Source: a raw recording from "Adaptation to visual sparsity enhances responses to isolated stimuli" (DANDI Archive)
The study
The authors image genetically targeted neurons in the optic lobe of living, head-fixed flies viewing light and dark patterns, and ask how ON (brightening) and OFF (darkening) pathway neurons adapt to stimulus sparsity, that is, whether contrast changes are rare and isolated or dense. The optic lobe is built of repeating columns; neighbouring columns serve neighbouring points of the visual field.

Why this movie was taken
It is one of many recordings collected across cell types and flies. Mi1 neurons (ON-pathway medulla cells) express GCaMP6f (brighter = more calcium; genotype listed as +;UASGC6f;R19F01) in a female 2-7 days old. One plane; first minute of 15 min; 4 raw frames averaged per frame, about 0.31 s apart at the stated 13 frames/s (the file also lists 3). Top: fluorescence, background subtracted. Bottom: difference from each pixel's median in this clip (grey none, white brighter, black dimmer). Both are smoothed, with fixed contrast. Stimulus identity and times are not recorded; scale unknown. Large alignment jumps were undone in 16 raw frames; remaining whole-image jumps are not neural activity. Paired black and white edges may be tissue motion, speckle is photon noise, and faint stripes may be stray stimulus light. Bleaching is uncorrected.

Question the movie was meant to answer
Does calcium in Mi1 neurons change during visual stimulation, and if so when, where and in which direction?

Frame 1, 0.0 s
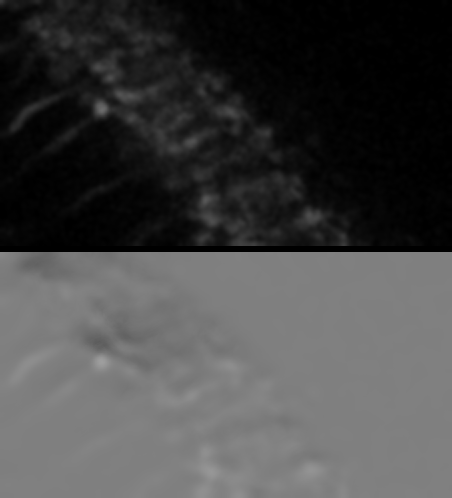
Mi1 neurons are medulla relay cells of the ON pathway, roughly one per column, so neighbouring cells report neighbouring points of the fly's view. In other work, brightening reduces glutamate release from L1, lifting inhibition from Mi1, but this is not the only route: Mi1 keeps its ON responses when its own glutamate-gated chloride channel is removed, and GABAergic inhibition also contributes (PMC6845231). Mi1 then depolarizes, calcium enters its terminals, and it excites T4, the first direction-selective ON cells, in layer M10. Mi1 arbors are concentrated around layers M1, M5 and M9–10. The experiment asks how such responses adapt when contrast changes are rare or dense.

Here GCaMP6f fills a diagonal band of patchy arbors, presumably the medulla neuropil. Brighter clusters along both margins and between them fit layered arbors, though I cannot assign layers with confidence. Thin, regularly spaced processes leave one side; they are probably cell-body fibres running to somata in the cortex, but no somata are in view, so they could be main Mi1 neurites linking to another layer, or belong to other neurons labelled by the driver.

Most of the arbors are dim, with baseline fluorescence that marks calcium and sensor level together, so a single frame cannot show whether the cells are responding. Differences from the median are modest and mixed in sign. The bright spot beside a dark patch at the band's edge, near the fibres, looks like displaced tissue, so I see no clear calcium response yet.

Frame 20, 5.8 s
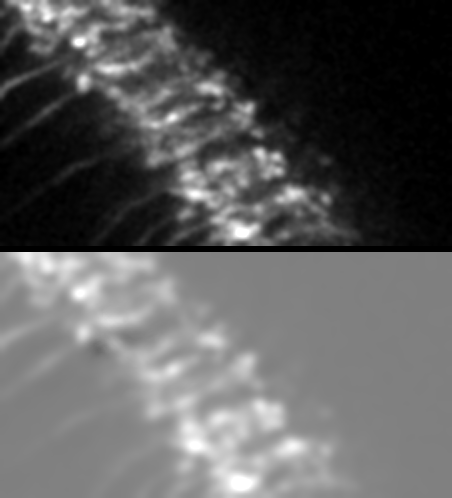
Mi1 neurons across the sampled columns raise and lower calcium together, three times in under six seconds. GCaMP6f brightens along the whole band by 0.9 s, falls back by 3.1 s, rises again at 4.0 s, is low at 4.9 s and is strongest at 5.8 s. The dim arbors at the start therefore look like a low-calcium phase.

The first fall is the cleanest evidence: between 0.9 and 1.8 s the same arbors dim almost in place while the background stays dark, which argues against tissue motion or stray light. A few processes near the fibre entry stay brighter at 1.8 s, so decay is uneven.

Such synchrony probably reflects a brightness change shared by many columns, with L1 disinhibiting Mi1 at each brightening and calcium being cleared between, but stimulus times are unknown. The tissue has shifted by 4.0 s and again by 5.8 s, exposing partly different arbors and fibres, so the larger last signal need not mean a stronger response per cell.

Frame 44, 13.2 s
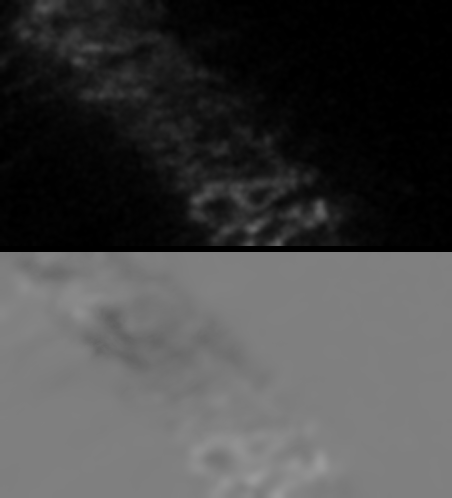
Mi1 calcium swings together across the sampled columns at an even pace, with four high phases near 6.2, 8.3, 10.3 and 12.0 s and lows near 7.1, 9.2, 11.4 and 13.2 s. The spacing of about two seconds points to a repeating brightness change shared by many columns, though stimulus times are unknown. The same arbors fade and recover almost in place between 5.8 and 8.3 s, so this swing is calcium rather than movement. The fibres leaving the neuropil brighten and fade in step with the arbors, which makes it more likely that they are Mi1 cell-body fibres, with calcium rising there too.

Columns are less uniform while calcium falls: at 6.8, 8.9 and 10.8 s the middle of the band is dimmer than its two ends. That could reflect local differences in brightness history or clearance, or uneven resting signal.

Within any group of columns the four peaks differ by no more than about a quarter and show no downward trend, so I see no clear adaptation. By 13.2 s the tissue has slid and ring-like profiles replace the familiar arbors. Even so, the signal had already dropped to less than half of its peak by 12.9 s, when the cycle would predict a low, so most of this dimming is probably calcium loss and only its depth is uncertain.

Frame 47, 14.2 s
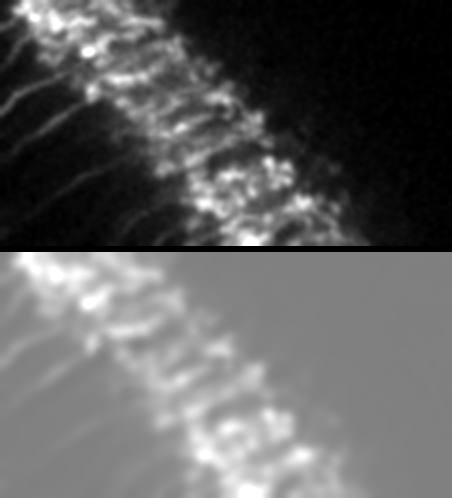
Mi1 calcium probably rises again across all the sampled columns, in under a second, while the tissue slides back toward its earlier plane. At 13.2 s the section still cuts the ring-like profiles. By 13.5 s some oblique arbor streaks are faintly visible in the middle of the band, and these same streaks brighten nearly in place by 13.8 s and again, more modestly, by 14.2 s. Tissue outside the neuropil stays dark, arguing against stray light. The fibres also reappear, but re-entry into the plane could explain that, and part of the arbors' gain and sharpening, so I would not use the full jump as a response size.

The middle columns, dim at 10.8 s, now rise with both ends, so they can still respond; their earlier lag was not a lasting silence. A shared brightening that disinhibits Mi1 through L1 remains the likeliest cause. There is no sign that responses are weakening, but with motion and unknown stimulus times this says little about adaptation.

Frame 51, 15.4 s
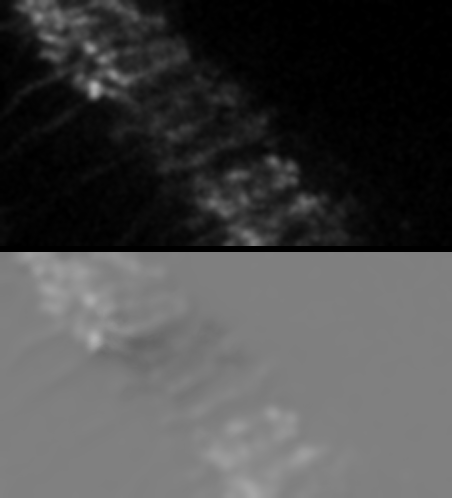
Mi1 calcium falls across all the sampled columns, returning toward a low phase in about 1.2 s. From 14.5 s the same arbors fade steadily and nearly in place, so this is calcium loss, with GCaMP6f's own unbinding contributing to the slope. Most of the fall comes between 14.5 and 15.1 s, slowing afterwards. The fibres dim over the same period, again fitting Mi1 cell-body fibres.

The middle columns fall first. They are clearly dimmer by 14.8 s and close to or slightly below their median by 15.4 s, while both ends remain above theirs. Uneven resting signal alone would not easily explain that difference, although earlier tissue shifts affect the medians and may create the darkest patch by the fibre entry. The middle columns may have lost their excitation sooner, or cleared calcium faster.

Probably a shared darkening, or the end of a brightening, let L1's glutamate inhibit Mi1 again; without stimulus times, decay after a sustained input remains possible.

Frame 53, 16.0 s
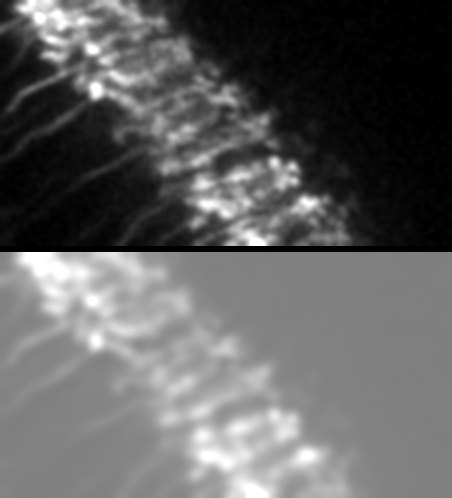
Mi1 calcium surges again across all the sampled columns, less than two seconds after the last peak and before both ends had fully settled. GCaMP6f is clearly brighter within 0.3 s and climbs further by 16.0 s. Each arbor cluster brightens in place while tissue outside the neuropil stays dark, so this is the cleanest rise since 14.2 s, with little room for motion or stray light.

The middle columns, near or below their median at 15.4 s, rise in the same 0.3 s step as both ends but stay dimmer. They therefore share the onset of excitation, and their earlier fall more likely reflects a lower resting signal, faster clearance or locally different input than a missed stimulus.

The fibres brighten too, some near the middle only distinctly by 16.0 s. Calcium may build more slowly there, though a slight focus change could contribute.

A shared brightening disinhibiting Mi1 through L1 remains the likeliest cause. The strong recovery shows no obvious depression at this short interval.

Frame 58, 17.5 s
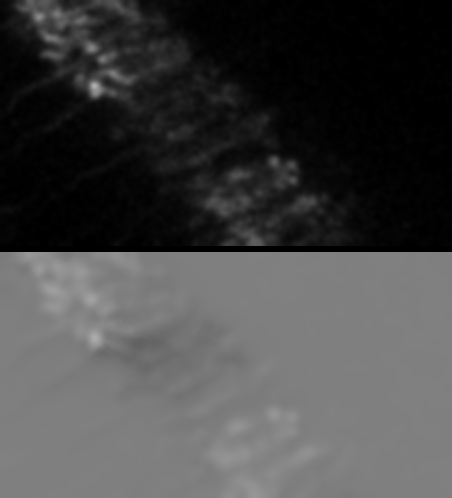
Mi1 calcium falls again across all the sampled columns, after a brief high phase. GCaMP6f holds nearly level from 16.0 to 16.3 s, begins to fall by 16.6 s, drops most between 16.6 and 17.2 s and is low by 17.5 s. The arbors fade almost in place and the fibres dim with them, so this is calcium loss, slowed in the readout by GCaMP6f's own kinetics.

The middle columns again reach low signal first, falling halfway about 0.2 s before the end opposite the far columns and slipping below their median by 17.2 s while both ends stay above theirs. Because this repeats the previous fall, a lasting local difference in resting signal, calcium clearance or input is more likely than a one-off event; altered medians may still deepen the darkest patch.

This completes six pulses since 5.5 s, spaced about 2.1 s apart on average. Such regularity makes a repeating brightness change, in which inhibition of Mi1 is alternately released and restored, the likeliest cause. The peaks show no decline from first to sixth, so no depression is evident at this pace, although plane shifts limit the comparison. Decay during sustained light could still shape each fall.

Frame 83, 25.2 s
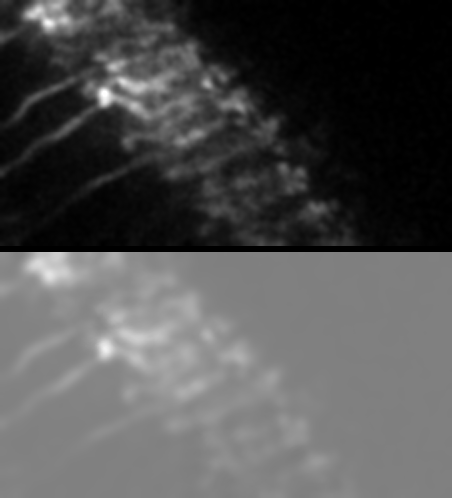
The two-second pulses of Mi1 calcium stop, and a slower, unequal rise replaces them. All sampled columns reach a floor by about 18.5–18.8 s, and no further pulse appears through 25.2 s. Instead calcium climbs over about two seconds and then holds. The middle columns beside the fibre entry lead: they are half-way up by about 19.5 s and settle at roughly two-thirds of their earlier pulse height. The end opposite the far columns reaches about 15–40 percent of its own, and the far columns less than a tenth, rising about a second later.

The middle columns previously lost signal first, but now lead and stay high. A fixed low resting signal or fast clearance cannot explain that reversal, so locally different input is likelier. Probably part of the view became steadily brighter, giving those Mi1 cells a lasting excitation; a change of network state is possible. The tissue holds still from 18.8 to 23.7 s, so this rise is calcium rather than focus.

The opposite end steps up to its brightest at 25.2 s, but just after the tissue shifts at 24.0–24.6 s, so that step is less certain. The two fibres entering near the active columns are bright by 20.0 s, while the next brightens later, strengthening their identity as Mi1 cell-body fibres.

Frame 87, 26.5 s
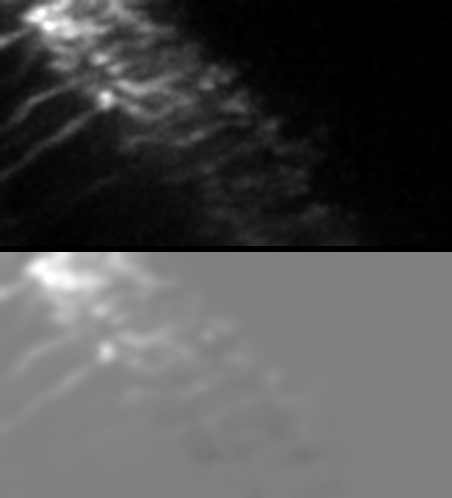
Mi1 calcium now moves in opposite directions in different columns at the same moment. From 25.2 to 26.2 s it drains gradually almost everywhere, most completely at the far end, which slips to or below its median. Then, within about 0.3 s, the opposite end surges: GCaMP6f brightens there and in arbors reaching toward the middle columns, while the far end keeps fading and the middle stays modestly above its median.

This strengthens the case for locally different input. Probably part of the view brightened and L1 released Mi1 there, while elsewhere Mi1 was losing excitation or being inhibited again. A moving or patchy pattern would fit, but the stimulus is unknown.

The fibre entering nearest the far end fades with its arbors, while the two near the middle dim less, so fibre calcium again tracks nearby columns. Some arbors change shape at 26.5 s, so a slight focus shift may inflate the surge.

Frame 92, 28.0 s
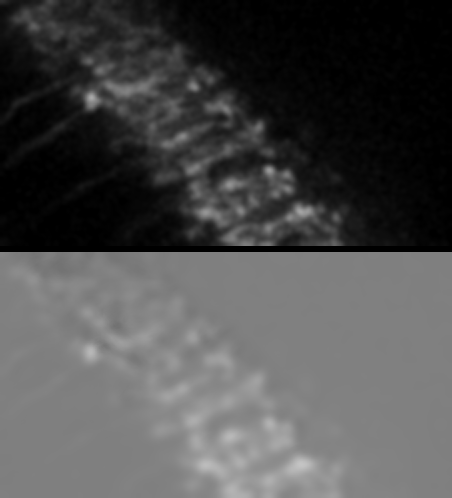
A wave of calcium crosses the Mi1 columns in order, so the surge at 26.5 s was its leading edge rather than mainly a focus change. The middle columns brighten strongly by 26.8 s while most of the far end stays dim. The far end follows by 27.1 s and is brightest near 27.4 s, when the first end is already falling. The rising front crosses the whole band in about 0.6 s. Decay keeps that order: by 28.0 s the first end is near its median, while the far end remains above it. The fibre nearest the far end also lights last.

Probably a bright edge moved across the view, letting L1 and its partners disinhibit neighbouring columns in turn. Spread between columns is possible but less likely, given that Mi1 receives columnar input.

Within a column the two margins of the neuropil rise nearly together, differing by less than a tenth of a second; the fibre side of some far columns looks ahead at 27.1 s mainly because it becomes brighter. The order therefore lies across columns, not along each cell.

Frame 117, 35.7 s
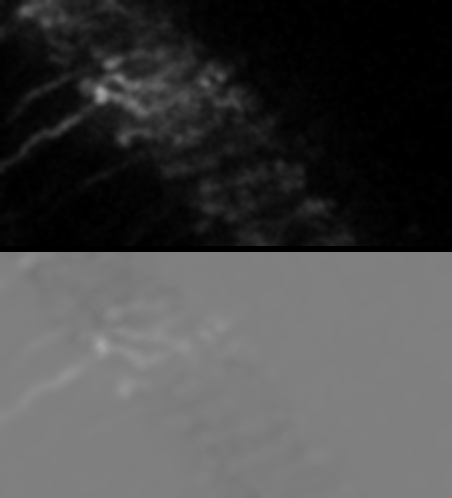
Mi1 calcium drops across the sampled columns and then stays low to moderate, with no surge like the previous wave at any sampled moment. By 29.2 s the far columns, the brightest at 28.0 s, have lost nearly all their signal and sit at or slightly below their median. They recover only faintly through 35.7 s. Probably L1 again restrains Mi1 here, or the scene offers no strong brightening; brief responses between samples could be missed.

The middle columns near the fibre entry dim too, but regain modest signal by 32.0 s and then roughly hold it. Weak local excitation or higher resting calcium could sustain this.

The two fibres there are much brighter at 32.0–35.7 s than at 28.0 s, although their arbors are dimmer. The arbors also shift and change shape gradually, so the fibres have probably moved into better focus. Fibre brightness is therefore a less reliable calcium readout than I suggested earlier, though slow calcium build-up remains possible.

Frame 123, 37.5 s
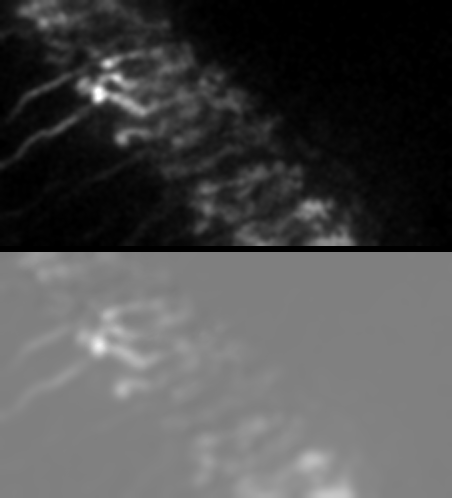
Mi1 calcium rises again, and this time the far columns lead, the reverse of the order in the wave at 26.5–28.0 s. The outermost far arbors begin to brighten by 36.3–36.6 s, the neighbouring far columns follow by 36.9 s, and both peak near 37.2 s. By 37.5 s those neighbours are already fading, while the middle columns near the fibre entry are still climbing and the opposite end has gained only modestly.

Probably brightening reached that part of the view first, so inhibition of those Mi1 cells lifted earlier. A moving edge is possible, but the response is strongest in the outermost columns and roughly halves in their neighbours, and columns between the far and middle groups respond weakly, so separate patches would fit too. Because the order has reversed, a fixed difference in response speed is unlikely to explain both sequences.

The far arbors keep their outlines as they brighten, supporting calcium; the sharpening middle arbors and fibres may also gain from focus. The two margins of the far columns brighten together here as well.

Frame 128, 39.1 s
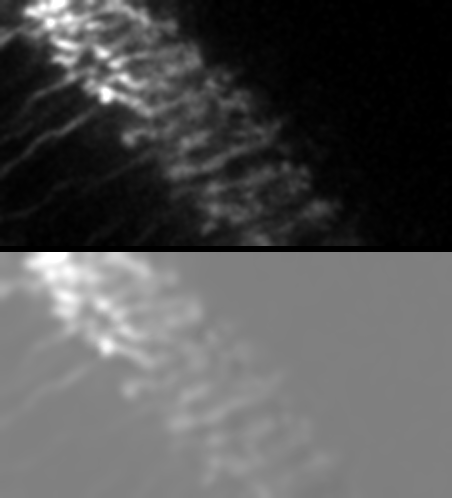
A second calcium wave crosses the Mi1 columns, running opposite to the one at 26.5–28.0 s. The columns just inside the outermost ones surge at 37.8 s, while the outermost, which peaked at 37.2 s, only keep fading. The columns between them and the middle follow at 38.2 s. The middle columns jump by 38.5 s, and the opposite end is brightest at 38.8 s. From the inner far columns to the opposite end the rising front takes about one second. Decay keeps that order: by 39.1 s the far columns are only slightly above their median.

Arbors keep their outlines as they light, so this is calcium. Onset at the opposite end is uncertain because part of it is missing from the picture at 37.8–38.2 s.

Probably a bright edge swept the view the other way, letting inhibition of Mi1 lift column by column. The previously weak in-between columns respond strongly, so they can respond, and a continuous sweep fits this event better than separate patches. The outermost peak could be the same sweep arriving early or a separate local event; its gap of about 0.8 s is longer than the steps between later columns. In other work, T4 extracts direction by combining such Mi1 signals with differently timed inputs.

Fibres near the far end brighten mostly at 38.2 s, close behind their arbors, which restores some confidence in them as a calcium readout.

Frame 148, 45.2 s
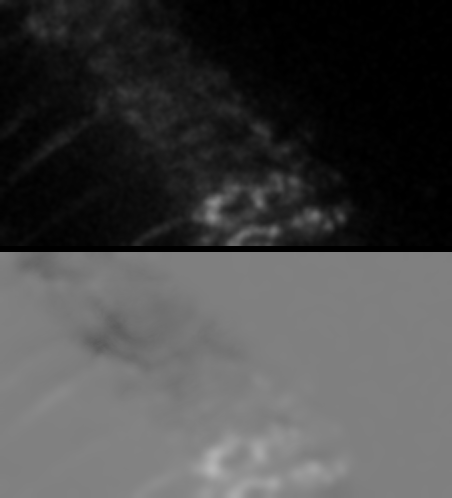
Mi1 neurons lose the calcium of the second wave and most then stay quiet for several seconds. The opposite end and middle columns, still bright at 39.1 s, are near their median by 40.0 s, and both are below it by 41.2 s. Recognizable arbors fade in place, so this first fall is calcium clearance. These columns stay low through 44.3 s, probably because Mi1 is inhibited again or the view offers little brightening.

The outermost far columns are the exception: they rise weakly by 40.0 s, hold through about 41.2 s and fade by 42 s, while their neighbours stay dim and the tissue is steady. At about a quarter of their height at 37.2 s, this is probably a small local response.

By 45.2 s the far columns alone are bright, along with a fibre entering beside them, while the middle stays below its median. Local brightening could have released those Mi1 cells. However, their arbors now appear as ring-like profiles and arbors elsewhere have changed shape, so tissue movement may have brought different processes into the plane. Whether this is a local response or the start of another wave cannot yet be told.

The middle fibre stands out at 44.3 s beside dim arbors, again limiting fibres as a calcium readout.

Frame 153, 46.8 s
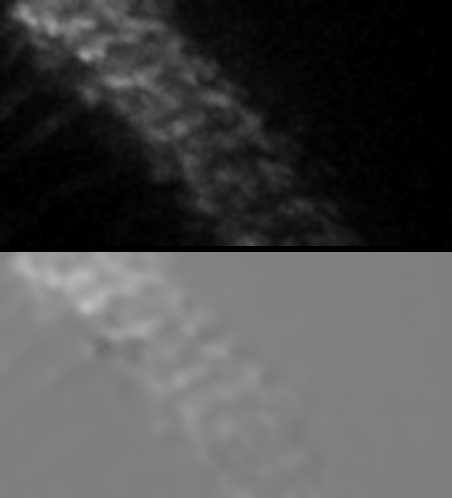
A third calcium wave crosses the Mi1 columns from the far end toward the opposite end, repeating the direction at 37.8–39.1 s. The far-column signal at 45.2 s was its start. Those ring-like arbors brighten sharply by 45.5 s and the in-between columns join them, while the middle stays low; part of the opposite end is missing from the picture at that moment. The middle is bright by 45.8 s; the opposite end is brightest at 46.2 s, as the far columns fade. The rising front takes about 0.7 s from the inner far columns to the opposite end. The outermost far columns respond only weakly.

Decay follows the same order and is fast: from 46.2 to 46.8 s the same arbors dim nearly in place, leaving the far columns near their median and the opposite end above it. The fibres fade with them, again supporting fibre calcium.

The tissue shifts around 45.5–45.8 s, replacing the rings, so peak sizes are unreliable, but movement would not easily produce this ordered rise and decay.

Probably another bright edge swept the view, lifting inhibition from each Mi1 in turn. The strong response after a quiet period fits recovered or undiminished responsiveness, but does not test adaptation.

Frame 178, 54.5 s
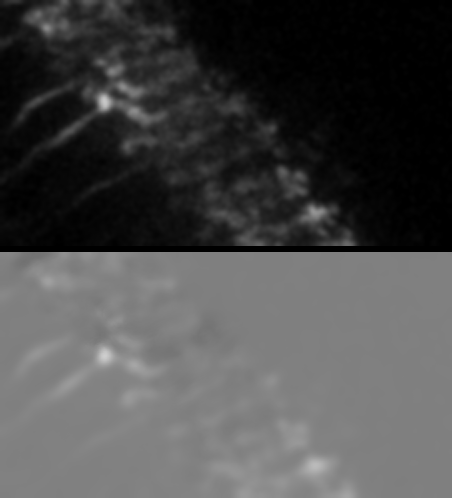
Mi1 calcium falls as the third wave ends, then rises in the outermost far columns alone: they brighten by 47.1 s, peak near 47.7 s, as strongly as at 37.2 s, and are dark again by 49.2 s. Their neighbours barely respond and the middle and opposite end only keep fading to at or below their medians. The previous wave crossed the band in about 0.7 s, yet nothing travels inward here, so this was probably a local brightening in that part of the view. The tissue moves slightly at its onset, but the two-second rise and decay in one patch is not explained by movement.

All columns then stay low through 52.0 s, consistent with renewed inhibition or little local brightening.

The plane shifts by 52.0–52.6 s, bringing sharp fibres, a bright swelling where one enters, and differently shaped arbors into view. From 52.6 s these profiles stay in place and nearly all columns brighten gradually: the opposite end roughly doubles by 53.5 s and then eases, the far columns more than double and are still climbing at 54.5 s, and the middle gains least. Mi1 calcium therefore rises slowly across the sampled columns, to roughly a third of a wave's peak and unevenly, with no wave. A shared, modest brightening would fit; the shift affects only the first part of the gain.

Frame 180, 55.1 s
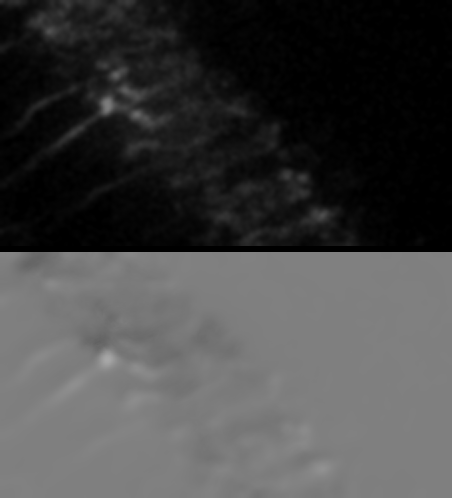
Mi1 calcium drops in near-unison across the sampled columns, with no visible order from one end to the other, unlike the decay of the waves. GCaMP6f declines slightly by 54.8 s, then falls mostly between 54.8 and 55.1 s. The paired arbors beside the swelling, the far clusters and the opposite end keep recognizable outlines as they fade. That supports calcium loss and suggests the preceding brightness included a real calcium elevation, not just newly exposed processes.

Probably a shared darkening, or the end of a brightening, let L1 restrain Mi1 again, with GCaMP6f's unbinding shaping the decline.

Many arbors in the middle slip to or below their median, while the swelling, its fibre and a far cluster stay above theirs. These may hold residual calcium, but their new position in the plane could also raise them. The tissue drifts slightly, and the fibre nearest the far end stays traceable, even over a longer stretch, as arbors dim; a small focus change may therefore exaggerate the fall.

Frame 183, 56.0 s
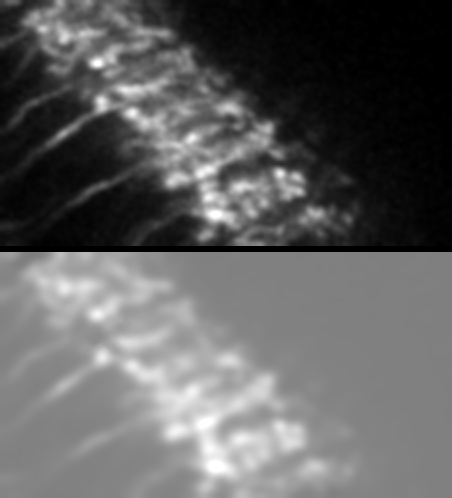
A fourth calcium wave crosses the Mi1 columns, from the opposite end toward the far end, the direction of the first wave (26.5–28.0 s) and the reverse of the second and third. GCaMP6f surges at the opposite end by 55.4 s, while the far columns are still at or below their median. The middle lights strongly by 55.7 s and the far columns by 56.0 s, when the opposite end has already begun to ease.

Probably a bright edge swept back across the view, letting L1 release each Mi1 in turn from the low phase at 55.1 s. Columns thus respond to both sweep directions, as expected if Mi1 supplies local ON signals and T4 computes direction downstream.

Alignment blurs 55.4 s, but the far arbors then brighten from 55.7 to 56.0 s within the same outlines, supporting calcium over motion. The last fibre, beside the far columns, becomes clear only at 56.0 s, again tracking its neighbours. This strong rise gives no sign of weakening, though changing planes prevent an amplitude comparison.

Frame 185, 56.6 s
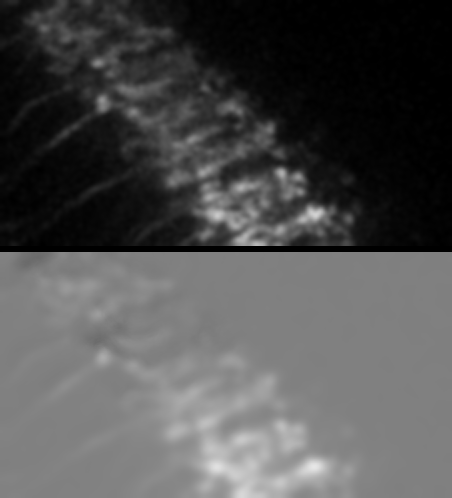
The fourth calcium wave runs on to the outermost far Mi1 columns while the columns behind it lose calcium. The outermost arbors, still fairly dim at 56.0 s, light up by 56.3 s and remain bright at 56.6 s. Over the same period the opposite end falls steadily to just above its median, the middle dims to a modest elevation, and the neighbouring far columns hold until 56.3 s before easing. Onset and decay therefore follow the same order.

Arbors keep their positions and outlines while some brighten and others fade, so neither tissue motion nor a whole-field light change explains this. Probably a bright edge is leaving this part of the view, with L1 releasing the last Mi1 cells as excitation wanes or inhibition returns behind it. GCaMP6f unbinding probably stretches the trailing decay.

The middle fibres dim with their arbors, while another short fibre becomes visible beside the outermost columns at 56.6 s, fitting a slightly delayed rise there.

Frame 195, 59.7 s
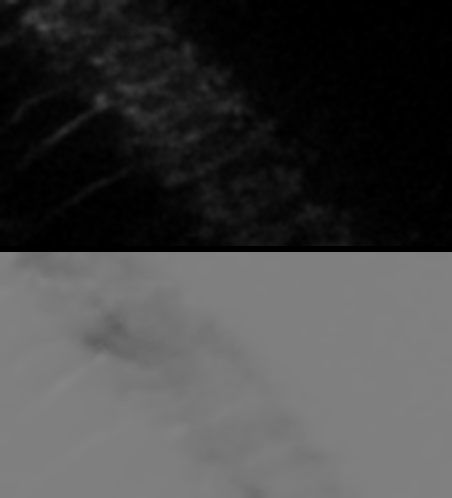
Mi1 neurons clear the calcium of the fourth wave in the order it arrived, then stay quiet. GCaMP6f falls most between 56.6 and 57.2 s, when the opposite end and much of the middle are already below their medians. The far columns are still above theirs at 57.2 s, reach them near 57.5 s and slip just below by 57.8 s. The arbors fade within the same outlines, so this is calcium loss, with indicator unbinding stretching the tail. Probably the bright edge has passed and Mi1 is inhibited again.

From 58.8 to 59.7 s, arbors at the opposite end and in the middle brighten only slightly, while the far columns stay dim. The middle fibres, faint at 57.5–58.2 s, become clearer than this weak gain would predict, so a small focus change is likely and I would not call it a fifth wave.

Signal below the median need not mean that calcium fell below rest, because the median itself includes these columns' active periods. The low here is close to the low near 4.9 s, so bleaching appears small, though the plane differs.

